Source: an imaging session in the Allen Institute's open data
# Inhibitory neurons of visual cortex take turns while a mouse runs and stand down together when it drinks

A running mouse watches a picture blink on and off. In its primary visual cortex, one set of inhibitory neurons rises while the picture is on. A second set, commonest near the brain surface, rises while the screen is blank. The two alternate, flash after flash.

Then the picture changes, the mouse earns a drop of water, and nine in ten inhibitory neurons lose activity within about a second and a half. They fall as far as they do when the animal stops dead, although the wheel is still creeping. A pause with just as much wheel movement but no licking lowers only some of them and barely moves their average. These cells seem to follow an internal state of being on the move, which wheel speed reflects only roughly. In this mouse, leaving that state shifted their fluorescence about three times as far as the appearance of a new image, the event it was trained to report.

## The circuit and the experiment

Cortical inhibition comes from several families of neurons. Parvalbumin (PV) cells inhibit the cell bodies of excitatory neurons, and somatostatin (SST) cells inhibit their dendrites. Cells containing vasoactive intestinal peptide (VIP) mainly inhibit SST cells, which inhibit them in return. Layer 1, at the surface, has further types of its own. These families are usually recorded one at a time. Here the calcium indicator jGCaMP8s was targeted to all inhibitory neurons, so they can be compared at the same moments. Their molecular identities are unknown, and every family name attached to them below is a guess.

The recording, from the Allen Institute, covers one hour in one male mouse nearly five months old. It follows 373 active inhibitory neurons in a column 400 µm wide, at eight depths from 34 to 324 µm, about 11 times a second. Activity is given as ΔF/F, the percentage by which a cell's fluorescence exceeds its baseline. Differences are in percentage points.

The mouse was still in training on a change detection task. One of eight natural images appeared for 0.25 s, followed by 0.5 s of grey, and repeated until another image replaced it. Licking promptly after the change earned water, and premature licks cut two thirds of the trials short. No flashes were omitted at this stage. The mouse caught 72% of changes in the first half hour and 20% in the second, while licking at 15% and 7% of comparable repeats, though some late licks may have been accidental touches. It ran for 72% of the hour. Even its gait followed the screen: while it ran, each repeated flash slowed it from an average of 32 to 25 cm/s.

## 1. Two groups alternate, and their proportions change sharply with depth

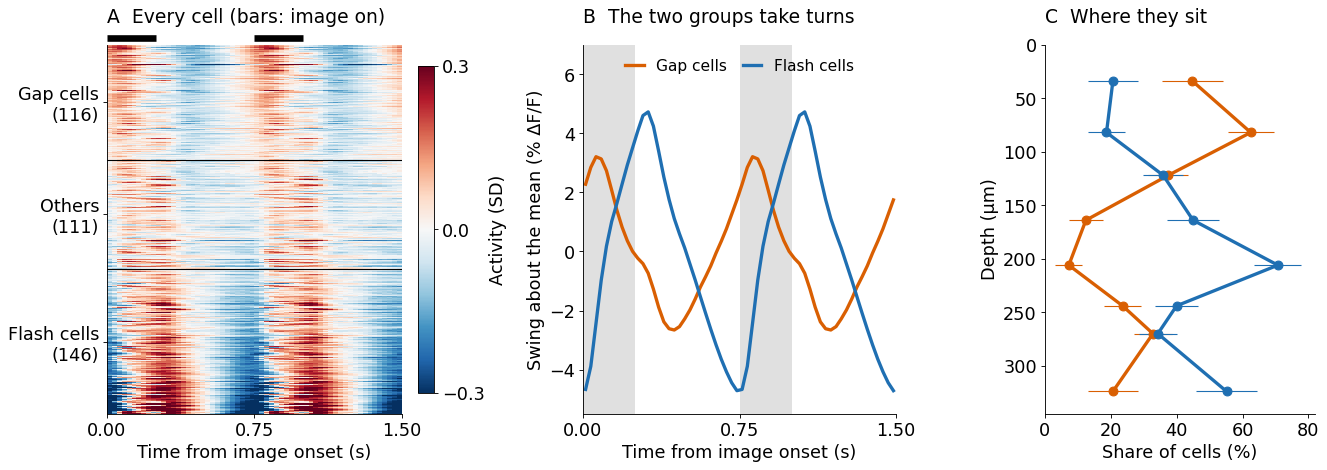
Of the 373 neurons, 116 (31%) climb during the last part of the grey interval (the shaded bands in the figures mark the image itself). I call them gap cells. They start rising about 0.2 s after the image disappears, peak about 0.09 s after the next one arrives, and decline while it is still on the screen. Another 146 (39%), the flash cells, rise with the image, peak at 0.29 s and decay through the grey. The typical swing is about 7 points in a gap cell and 8 in a flash cell.

The groups are two ends of a continuum, with the remaining 30% of cells between them. Each cell's place on it is very reliable, however: separate sets of trials give almost the same values (correlation 0.97). The climb belongs to the cell bodies, since the tissue surrounding most gap cells is dimming at that moment.

At 82 µm, 30 of 48 cells are gap cells and only 9 are flash cells. At 206 µm the balance is reversed, with 3 gap cells and 29 flash cells among 41. Gap cells also make up 45% of the sample at 34 µm, in layer 1, and return to 27% below 240 µm. Between 82 and 206 µm their cell bodies are smaller than those of flash cells, about 11.7 against 13.4 µm across. Above and below that range the two groups are similar in size.

In this same task, identified VIP cells ramp up between familiar images and are suppressed when the image appears (Garrett and colleagues, eLife, 2020). The small, superficial gap cells probably include many VIP cells, and the flash cells many SST and PV cells. The larger, deep gap cells may be something else. The rhythm is evidently present during training, before the mouse has reached the stage with omitted flashes. It need not be a prediction of the next image. Recovery from the inhibition caused by the last one would look the same.

## 2. Running switches the gap rhythm on

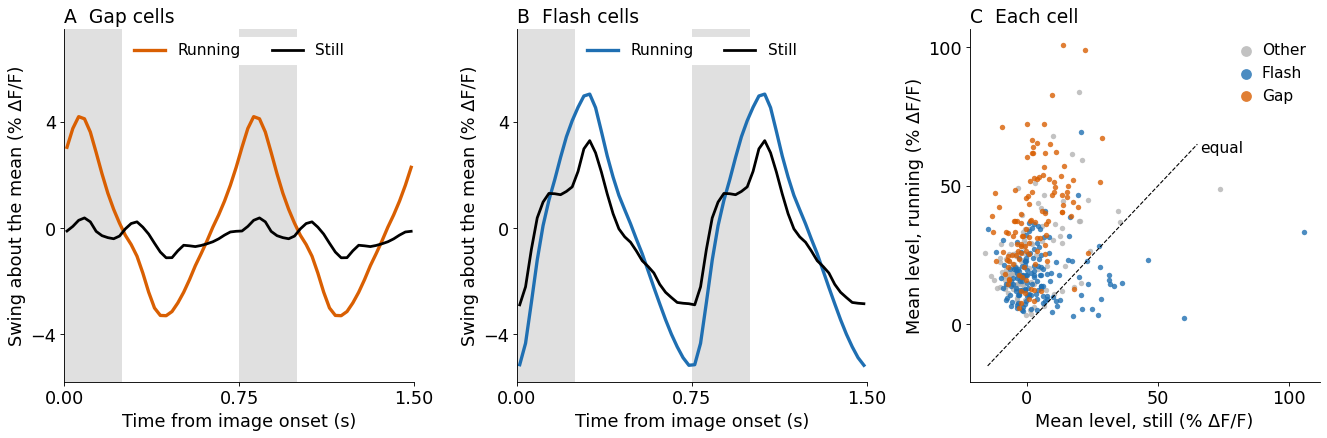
Running raises the activity of 315 cells (84%) and lowers that of 15 (4%). Each cell's relation to running is similar in the two halves of the hour (correlation 0.85). The size of the effect depends on the group. From stillness to running, gap cells go from a mean level of 3% to 38%, and flash cells from 6% to 18%. Little movement is needed. Speeds of 2 to 10 cm/s produced about two thirds of the effect of full speed, or about half when the mouse had not just been running faster.

The gap rhythm nearly vanishes at rest. The climb late in the grey interval measures 4.1 points during running and 0.4 during stillness. Flash cells keep about half their average response, 4.8 points against 9.0, although two thirds of them individually at least double it when the mouse runs. The alternation is therefore a property of the moving animal.

Because the mouse brakes at each flash and speeds up in each gap, gap cells might simply be copying its speed. They are not. Their climb is the same 4.1 points in cycles when the mouse holds a steady pace, and is still 2.8 points when it slows during the gap. Nor is the loss at rest an effect of time. Most stillness came late, and the climb during late running was as large as during early running.

Locomotion is known to raise the activity of VIP, SST and PV cells during visual stimulation (Pakan and colleagues, eLife, 2016). A likely mechanism for the rhythm is that running supplies gap cells with a steady drive, perhaps through acetylcholine, and each image cuts a notch in it through local inhibition. A resting gap cell has little activity to cut.

## 3. Drinking lowers inhibitory activity at every depth

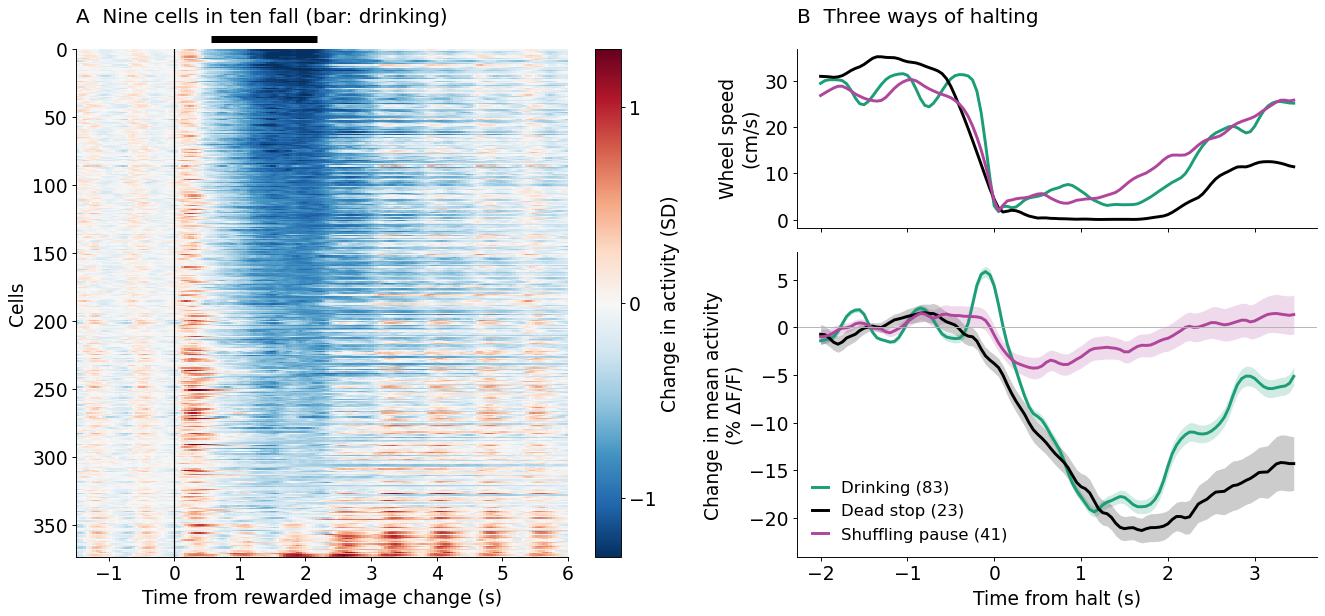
On a successful trial the mouse brakes, licks about 0.56 s after the change, and drinks for about 1.6 s. After a brief visual response, 335 of the 373 cells (90%) fall significantly and only six rise. Mean activity drops from 23% to 6%, with the trough about 1.5 s after the change. The population fell on 88 of 90 rewarded changes. At randomly chosen flashes, fewer than 1% of cells show such a fall.

Between 78% and 95% of cells take part at each depth. Gap cells lose 26 points and flash cells 10. Their fluorescence also recovers at different rates. Flash cells are back to their earlier level about 3 s after the change. Gap cells are then less than halfway back, and at 7 s they are still slightly low. Much of that lag probably reflects slow calcium. Once its decay is allowed for, gap cells resume their earlier activity within about 3 s, as the mouse sets off again. Flash cells overshoot theirs by about half at that moment, so the balance briefly favours them.

Vision continues through the trough. Flash cells keep roughly 60% of their response to each flash, and on 96% of trials the population's activity still identifies the image shown during drinking.

This fall was not the obvious expectation. In mice learning an auditory task, reward activates most VIP cells across the cortex, visual cortex included (Szadai and colleagues, eLife, 2022). Here 97% of gap cells, the best candidates for VIP cells, go down. One difference may be the starting point. This mouse was usually running when it earned water, so the loss of running drive could bury a smaller reward signal.

Part of the dimming could be optical, caused by blood flow or brain movement. Two small, bright, weakly fluctuating objects dimmed by 7% during drinking, against 14% for the typical cell. But an optical effect would hardly explain the different recovery times of intermingled cells, or the cells that brighten. The fall also remains in 92% of cells when all the surrounding glow is discounted. Its existence is more secure than its exact size.

## 4. The fall needs no water, and wheel speed explains only part of it

The mouse's halts can be sorted, after the fact, into three kinds, compared in the right half of the figure above. In 83 halts to drink, the wheel kept creeping forward at about 5 cm/s, and activity fell by 18 points. In 23 dead stops, with no licking and a motionless wheel, it fell by 20 points. In 41 shuffling pauses, with no licking and the wheel rocking back and forth at about 5 cm/s, it fell by only 2 points. The contrast holds within the second half hour alone, where the falls were 21, 20 and 3 points.

The small average in shuffling pauses hides a split. Gap cells lose about 7 points, a quarter of their fall during drinking, while flash cells gain about 2. Roughly a third of all cells fall and one in seven rises. Drinking and dead stops take both groups down together.

Water is therefore unnecessary. A dead stop does as much, and the cells that fall most in dead stops tend to fall most in drinking (correlation 0.71). Ten halts with sustained licking at an unrewarded spout also brought activity down to 6%, the drinking level, though from a lower start.

Wheel speed is insufficient too. Away from licking, the recent history of speed, together with the image and the time in the session, predicts 71% of the fluctuation in mean activity. Depending on the form assumed for it, that relation predicts only a quarter to a half of the fall during drinking.

My reading is that these neurons receive a signal of active engagement in movement. It stays largely on while the mouse shuffles between runs, and goes off when the mouse rests or turns to the spout. Arousal pathways or input from motor areas could carry it. The pupil was not available here, and the body's movements surely differ between shuffling and drinking, so the source remains open. The practical lesson is firmer: equal wheel speed does not mean equal inhibitory state.

## 5. A few cells run against the crowd

The 15 cells that running suppresses form a recognisable minority. Thirteen are flash cells, none of the 15 falls significantly during drinking, and eleven lie at 206 µm or deeper, as most flash cells do. Six cells in the whole population rise during drinking, by 5 to 28 points, and at least five of them belong to this minority. Fourteen of the 15 remain suppressed by running when the periods around rewards are left out. As a group they peak about 2.6 s after a rewarded change, just after drinking ends.

The textbook account has running excite VIP cells, which then silence SST cells. These few neurons are candidates for the targets in that account, but they do not simply mirror the gap cells. They gain about 20 points in shuffling pauses, when gap cells fall least, and only 2 to 5 in the first two seconds of a dead stop or a drink, when gap cells fall most. They may need both a release from inhibition and the drive that persists during shuffling.

Most flash cells do not fit the account at all: 106 of 146 gain activity with running. With speed and image accounted for, their slower fluctuations correlate positively with those of superficial gap cells (0.13), and even the minority's correlation is only weakly negative (−0.05). Shared drive probably masks whatever inhibition passes between the groups. That agrees with evidence that the simple account fails once visual stimuli are present (Dipoppa and colleagues, Neuron, 2018).

## 6. Gap cells share a ranking of the images, while flash cells differ

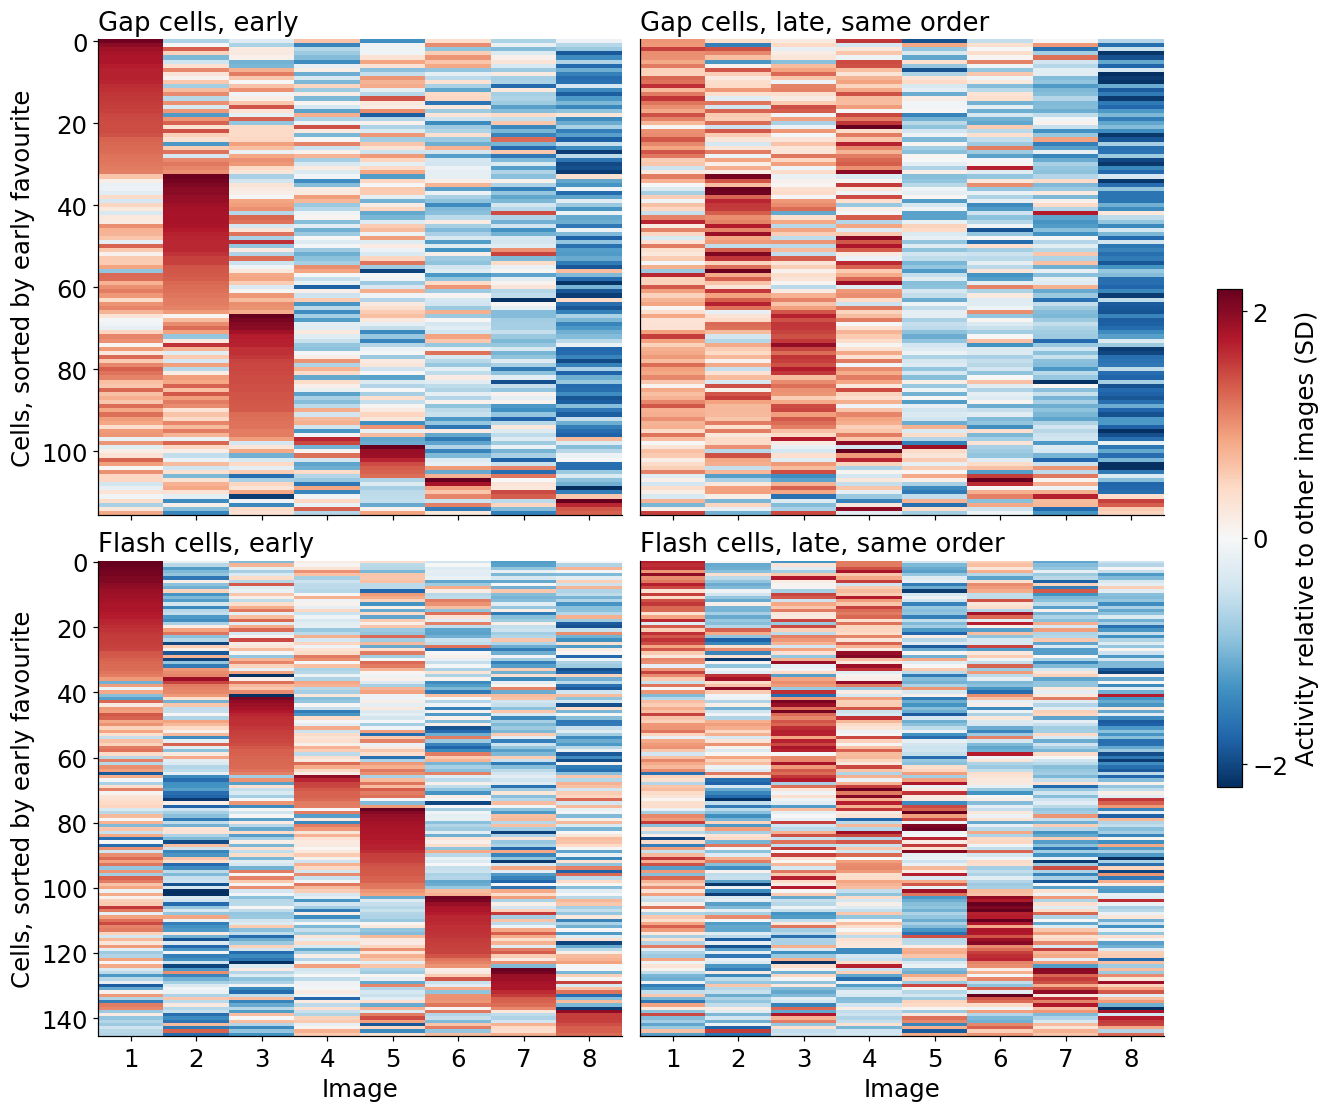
Almost every cell (366 of 373) has a level of activity that depends on which image is repeating, beyond the effects of speed and time. The population identifies the image on 99% of single repeated flashes held out for testing. Flash cells alone achieve 98% and gap cells 88%, where chance is 12.5%.

The two groups carry this information differently. Gap cells largely agree. Of them, 83% favour one of the same three images, and 64% are least active for one and the same image, number 8 in the figure. During running, their mean level ranges from 26% under that image to 50% under the best. The preferences of two gap cells correlate at 0.46 on average, against 0.11 for two flash cells. Over the whole hour, no image is the favourite of more than 21% of flash cells. The surrounding tissue is also dimmest for image 8, but discounting its glow entirely leaves the agreement among gap cells at 0.44. The agreement lies in the level they sustain across repeats; in their quick response to each flash they agree no more than flash cells do.

Gap cells may pool input broadly enough to report one overall property of a scene, while flash cells sample more particular sets of excitatory neighbours. Contrast is a candidate property, since VIP and SST cells have complementary contrast tuning (Millman and colleagues, eLife, 2020). The pictures were not available to test this, and an effect of the images on arousal is also possible.

Preferences mostly survive the hour, despite the collapse in performance. A cell's early and late profiles correlate at a median of 0.80, and 51% of cells keep exactly the same favourite. Random halves of the session give 0.89 and 60%, so there is modest drift on top of noise. Gap cells drift towards one another, agreeing about twice as strongly in the second half hour as in the first. Patterns from the first 20 minutes still identify 92% of images in the last 20.

One tempting reading fails. On the first flash of a new image, the population's fluorescence still points to the old image 82% of the time, which looks like the memory the task requires. But once the slow decay of calcium is allowed for, activity points to the new image 93% of the time and the old one 1%. The lingering pattern gives no good evidence of remembered firing.

## 7. The change signal is as large when the mouse fails to report it

A new image evokes about twice the rise of a repeated one, 6.3 against 2.9 points across the population. The increase is significant in 154 cells (41%), including 49% of flash cells and 38% of gap cells. Only five cells respond less. The simplest mechanism is that a new image arrives through inputs that repetition has not yet weakened.

The extra response is 3.3 points on the 90 changes that the mouse caught and 3.4 on the 130 that it missed, with an uncertainty of about 1.4 points on the difference. Most misses came late, but neither half hour alone shows a reliable difference. While the image is on the screen, the population distinguishes a change from a repeat with 78% accuracy in both cases. Gap cells were somewhat more active before successful trials, but only in the second half hour, and the effect is marginal once speed and time are considered.

Many missed changes did not go unnoticed. When the mouse was running, they still made it brake from 36 to 16 cm/s on average, far more than a repeat did. Its failures probably arose beyond this circuit, from fading motivation to lick for example.

## What this one session supports

In this mouse, behavioural state sets how active the inhibitory network is, the image sets the pattern across its cells, and the flash cycle sets which group leads. Lower inhibitory activity during drinking need not mean that excitatory neurons are released. They were not recorded and may well fall at the same time.

One slow change remains unexplained. At matched running speed, cells below 200 µm brightened by a median of 17% over the hour, while superficial cells on average did not. Each cell's brightness during drinking shifted in step, so a drift in focus could be responsible, and I do not count it as a sign of satiety or learning. A single session also cannot show how the gap rhythm develops with training. The clearest prediction for later molecular identification is that the small, superficial gap cells will be rich in VIP cells.

